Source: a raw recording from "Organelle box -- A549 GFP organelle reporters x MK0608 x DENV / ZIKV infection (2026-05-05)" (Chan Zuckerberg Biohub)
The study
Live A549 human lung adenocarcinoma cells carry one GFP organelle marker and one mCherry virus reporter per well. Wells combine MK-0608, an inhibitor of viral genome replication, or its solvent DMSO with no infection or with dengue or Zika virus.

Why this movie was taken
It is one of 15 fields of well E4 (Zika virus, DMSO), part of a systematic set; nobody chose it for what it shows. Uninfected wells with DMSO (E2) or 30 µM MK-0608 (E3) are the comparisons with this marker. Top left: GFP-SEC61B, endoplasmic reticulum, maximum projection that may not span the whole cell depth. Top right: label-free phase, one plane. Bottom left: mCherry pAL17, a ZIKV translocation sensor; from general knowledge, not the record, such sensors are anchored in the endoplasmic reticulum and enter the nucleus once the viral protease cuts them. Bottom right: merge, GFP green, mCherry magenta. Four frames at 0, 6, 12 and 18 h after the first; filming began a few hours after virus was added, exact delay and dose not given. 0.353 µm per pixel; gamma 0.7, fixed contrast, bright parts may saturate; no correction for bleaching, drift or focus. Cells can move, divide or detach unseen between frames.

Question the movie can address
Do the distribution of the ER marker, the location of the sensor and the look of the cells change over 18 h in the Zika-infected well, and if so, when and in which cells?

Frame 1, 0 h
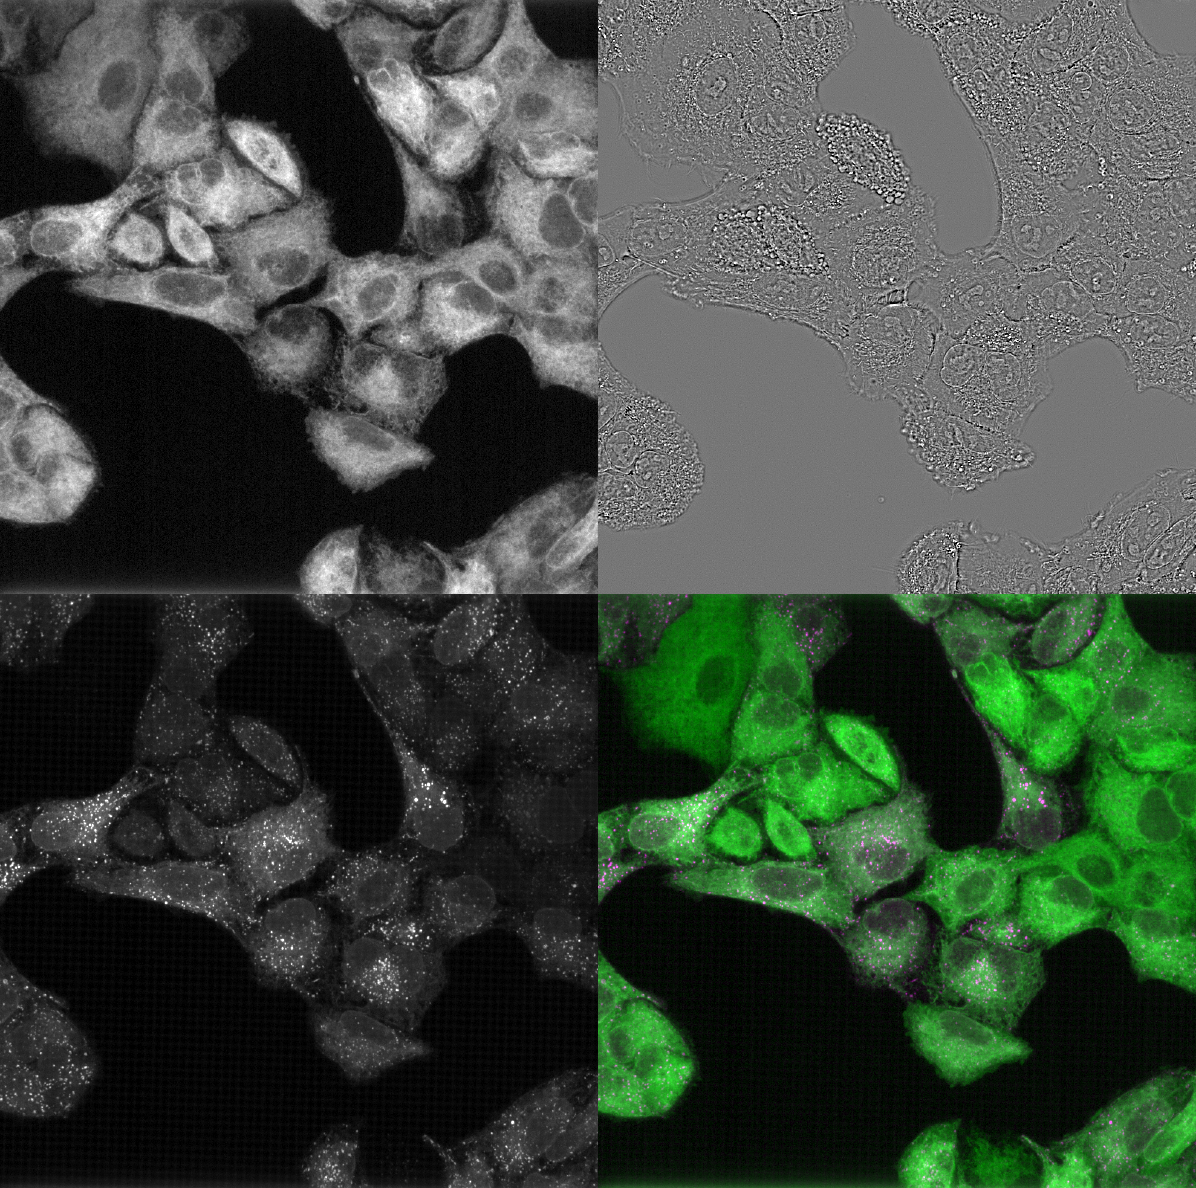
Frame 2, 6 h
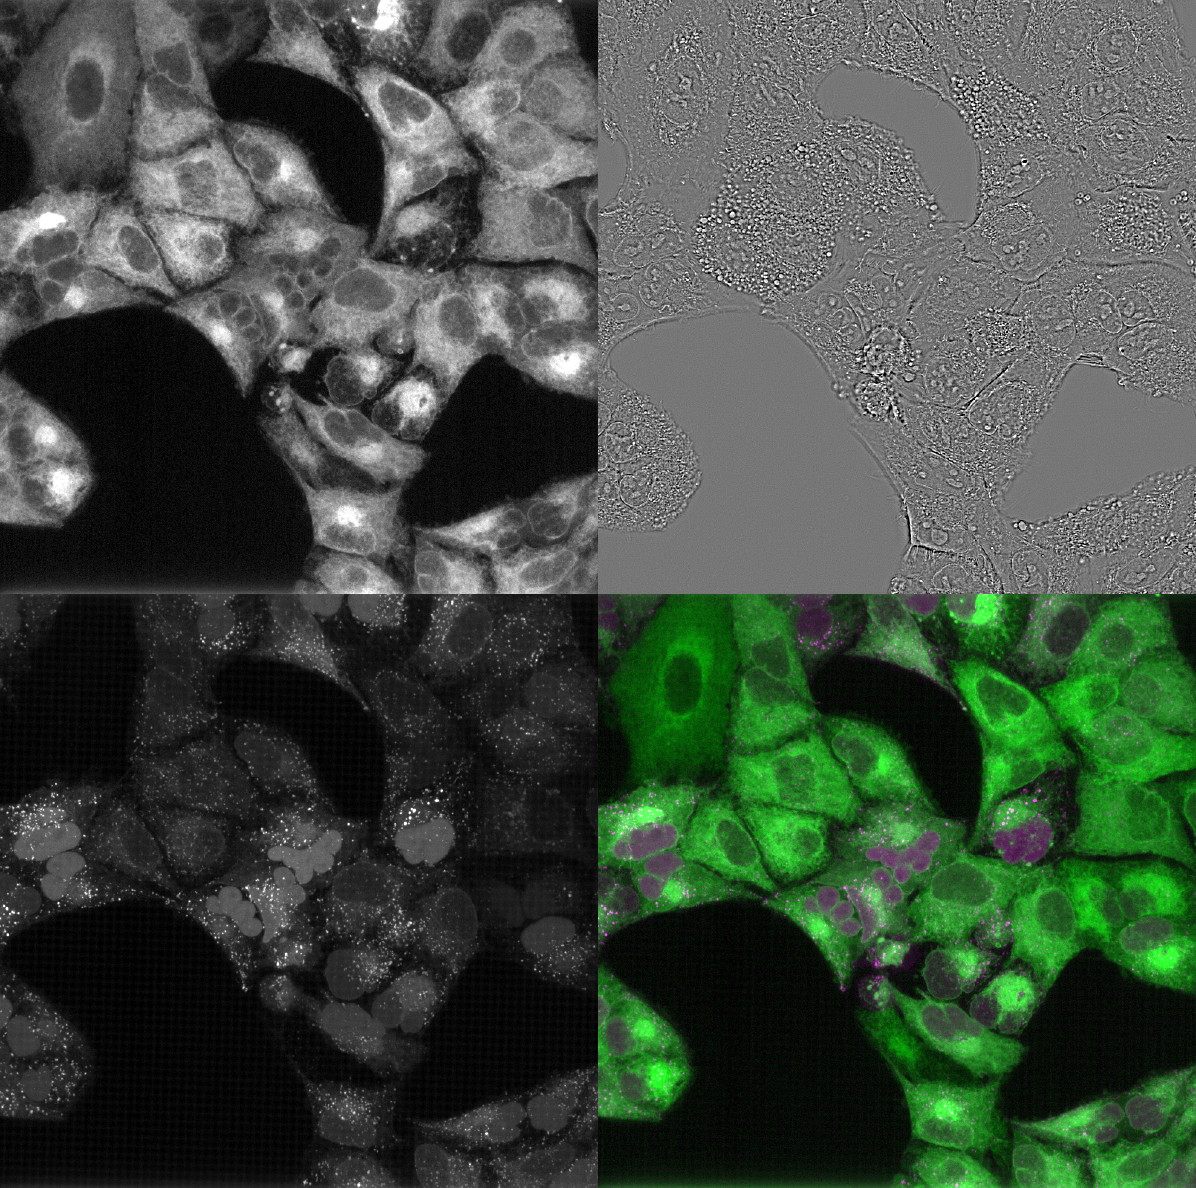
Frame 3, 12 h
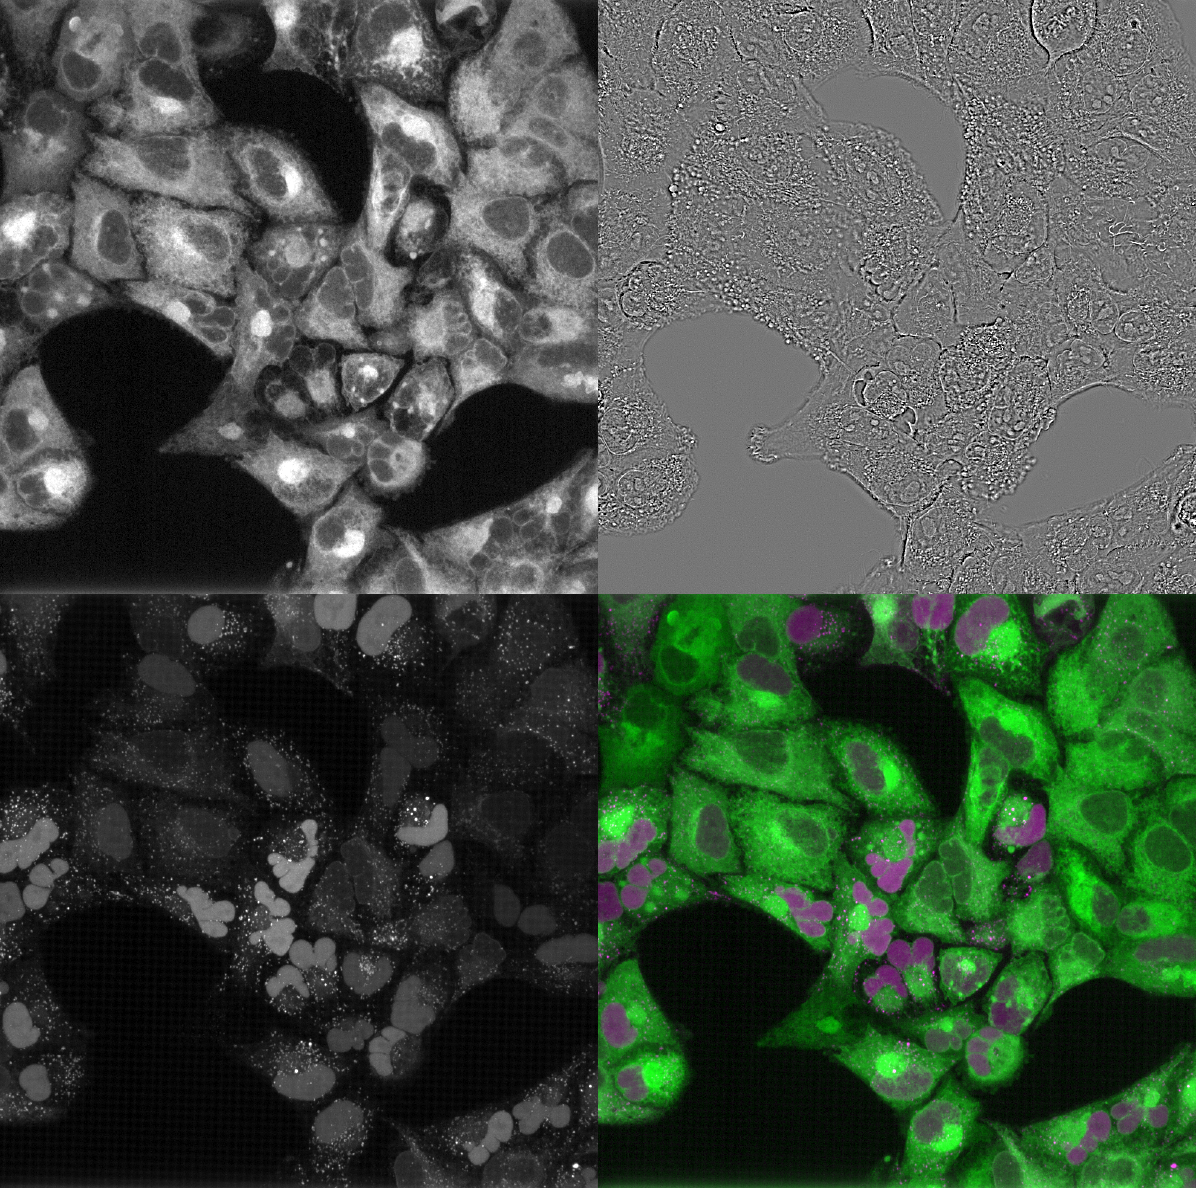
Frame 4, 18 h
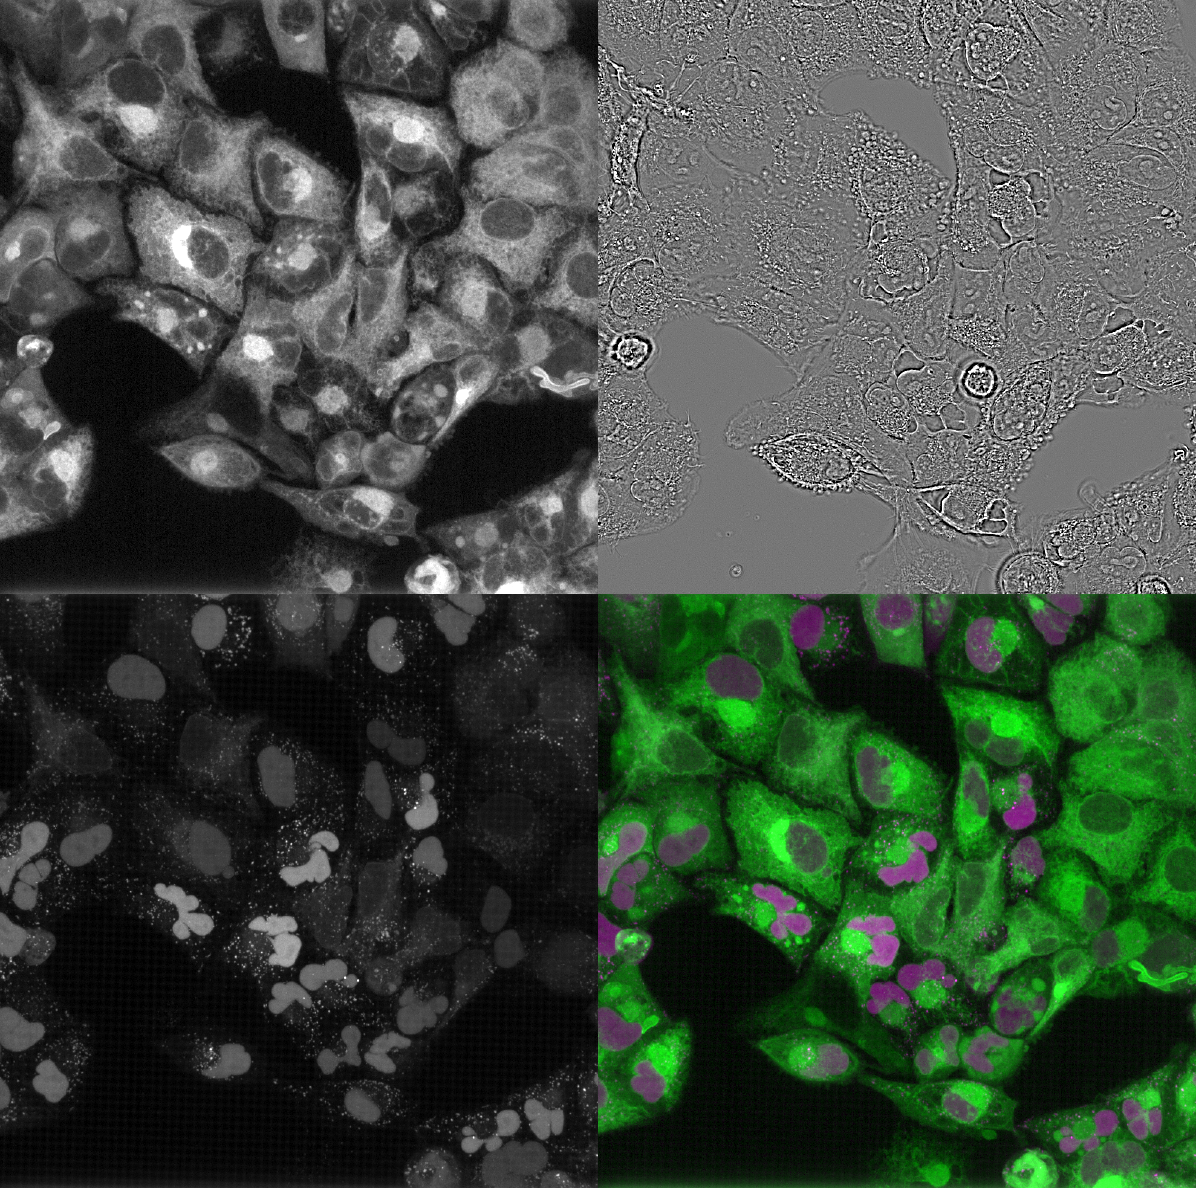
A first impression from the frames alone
One cell appears to gather ER first and bend its nucleus afterwards. At 6 h this cell has an ER patch beside a roughly oval nucleus. At 12 h the patch is a compact, bright mass or crescent. By 18 h the mass is broader and grainier and the nucleus appears curved around it, while nuclear sensor stays modest. Most other cells changed ER, nucleus and sensor within one interval, so a visible order within a single cell is informative. The inference is that a growing replication-type ER compartment, or the microtubules gathering it, deforms an initially simple nucleus before much sensor has been released. Six-hour sampling and the projection leave rotation or overlap possible.

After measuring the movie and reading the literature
Apparent nuclear bending is ER overlapping the nucleus
In one Zika-infected cell the endoplasmic reticulum gathers into a bright mass beside the nucleus, but the nucleus's outline does not bend around it: the red sensor shows a smooth oval nucleus at both 12 and 18 hours, and the "bend" appears where ER overlaps the nucleus in the image.

The claimed order, ER gathering first and nuclear bending later, is seen in none of the four cells followed by hand, including the named one. Two needed tests could not be run: the nuclear outline at 6 h could not be drawn reliably, and no depth data are available.

Zika virus gathers endoplasmic reticulum into a mass beside the nucleus, and nuclei beside such masses are often bean-shaped. The named cell sits at the lower-left rim of the upper gap. Its ER gathering is real: 2.4, 3.1 and 2.5 times the cell's median ER signal at 6, 12 and 18 h, with half-height area growing from 42 to 70 µm2. Clipping affects 12 h, and the mass is not measurably grainier later. Detected masses are more frequent in four infected fields of one well than in single E2 and E3 fields, though detections include some false ones and E3 has a few bright masses.

The bend rests on the dark hole in the ER projection, C-shaped at 18 h. The mCherry nucleus is oval at both times: over four thresholds, solidity 0.945-0.959 at 12 h and 0.960-0.975 at 18 h, concavity at most 1.0 µm. One tighter outline gave 1.8 µm. Five cleanly outlined bent nuclei in the same movie give 2.1-4.8 µm, one of them threshold-sensitive. The 'bay' holds 96% of the mCherry of the rest of the nucleus, over three times that of the ER mass outside it, and the channels agree to 0.4 px. So in this cell ER projection overlap can produce the bend. That the ER lies above or below the nucleus is inferred; a vertical dent remains possible, since the bay is slightly dimmer and the record does not say how the mCherry panel was made.

Sensor release was not late. Nucleus over cytoplasm rose from about 1.3 to 5.4 by 12 h and 6.1 by 18 h.

Against a wider negative: the five controls show that truly bent nuclei do cup ER masses here. This result says nothing about how those arose. Cell D keeps an oval nucleus beside its mass at 12 and 18 h; cell B was notched at 6 h before a comparable mass; cell C is oval only by eye. Microtubules and force were not tested.

No paper comes with the data. PMC8699624 already describes the ER mass with a bean-like nucleus, and PMC10754076 its live formation. Little is left as new: take nuclear shape from a nuclear signal, not from the hole in an ER projection.

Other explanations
1. A dent or fold pressed in from above or below, hidden in the mCherry silhouette: about 10%. For: bean-shaped nuclei beside Zika ER masses are published (PMC8699624) and seen here in other cells. Against: mCherry in the bay is only about 4% dimmer. Needs the 3D stack; cannot be run.
2. True lateral bending after ER gathering: under 5% in this cell. Against: a check.
3. ER first, bending later as a general order: untested. Three other cells: D has a mass at 12 and 18 h and an oval nucleus at both (0.966 at the tight threshold that excludes the mass; 0.97 at 18 h); looser thresholds at 12 h included the mass and read 0.92-0.93. C has a crescent at 18 h and a near-oval nucleus by eye; its measured outline (0.92-0.95) includes mass signal and is not used. B already had a notched nucleus at 6 h without a comparable compact mass, then a mass with a truly bilobed nucleus at 12-18 h, so its order is unresolved.
4. Wrong cell linked across frames: about 5%; place, neighbours and area (about 220 µm2 at 12 and 18 h) agree.
5. Channel misalignment: excluded at the scale needed (0.4 px or less).
Rivals 1-2 compete with the best explanation; 3-5 are checks, not exclusive shares.

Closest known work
Nearest: PMC8699624 (opened, passages). Zika gathers ER into a compartment beside the nucleus (23% of infected cells at 12 h, 79% at 24 h), with the nucleus 'typically distorted into a concave bean-like shape'; microtubules organise it. Same: ER mass; nuclear concavity is known beside it. Differs: SNB19 cells; I found no ER-nucleus order within single live cells. Its text cites Figure 1 and Movie S1 for the concave nucleus. Left as new here: nothing beyond one cell whose nucleus is not visibly bent.
PMC10754076 (opened, passages): live imaging of Zika ER clusters growing, merging and converging beside the nucleus, 50-300 µm2, independent of microtubules and actin. Same: ER event. Differs: no nuclear-shape result in passages read.
PMC9640912 (opened, passages): ER-anchored protease sensor with ER marker in live dengue-infected U2OS cells; translocation from about 8 h, correlated with ER signal. Differs: no nuclear shape in passages read.
PMC13288479 (opened, passages): Zika and West Nile replication vesicles cluster at the MTOC in A549, aggresome-like. Differs: no bending order in passages read.
PMC13517270 (opened; nuclear-shape terms gave no match): Zika NS3 forms a replication-compartment-like structure.

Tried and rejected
Automatic nuclear segmentation in six movies (solidity against ER patch and sensor): rejected because uninfected wells gave as many 'nuclei' with comparable values; its null difference (p = 0.47) and weak correlations (0.21, 0.17) are not used.
6 h nuclear outline: rejected, leaks into cell edge or ER mass. The leaking GFP outlines looked concave (3.6-4.5 µm at three of four thresholds), so a nuclear dent at 6 h is not excluded.
Controls c2 and c5, and cell C's outline: dropped after viewing the contours.

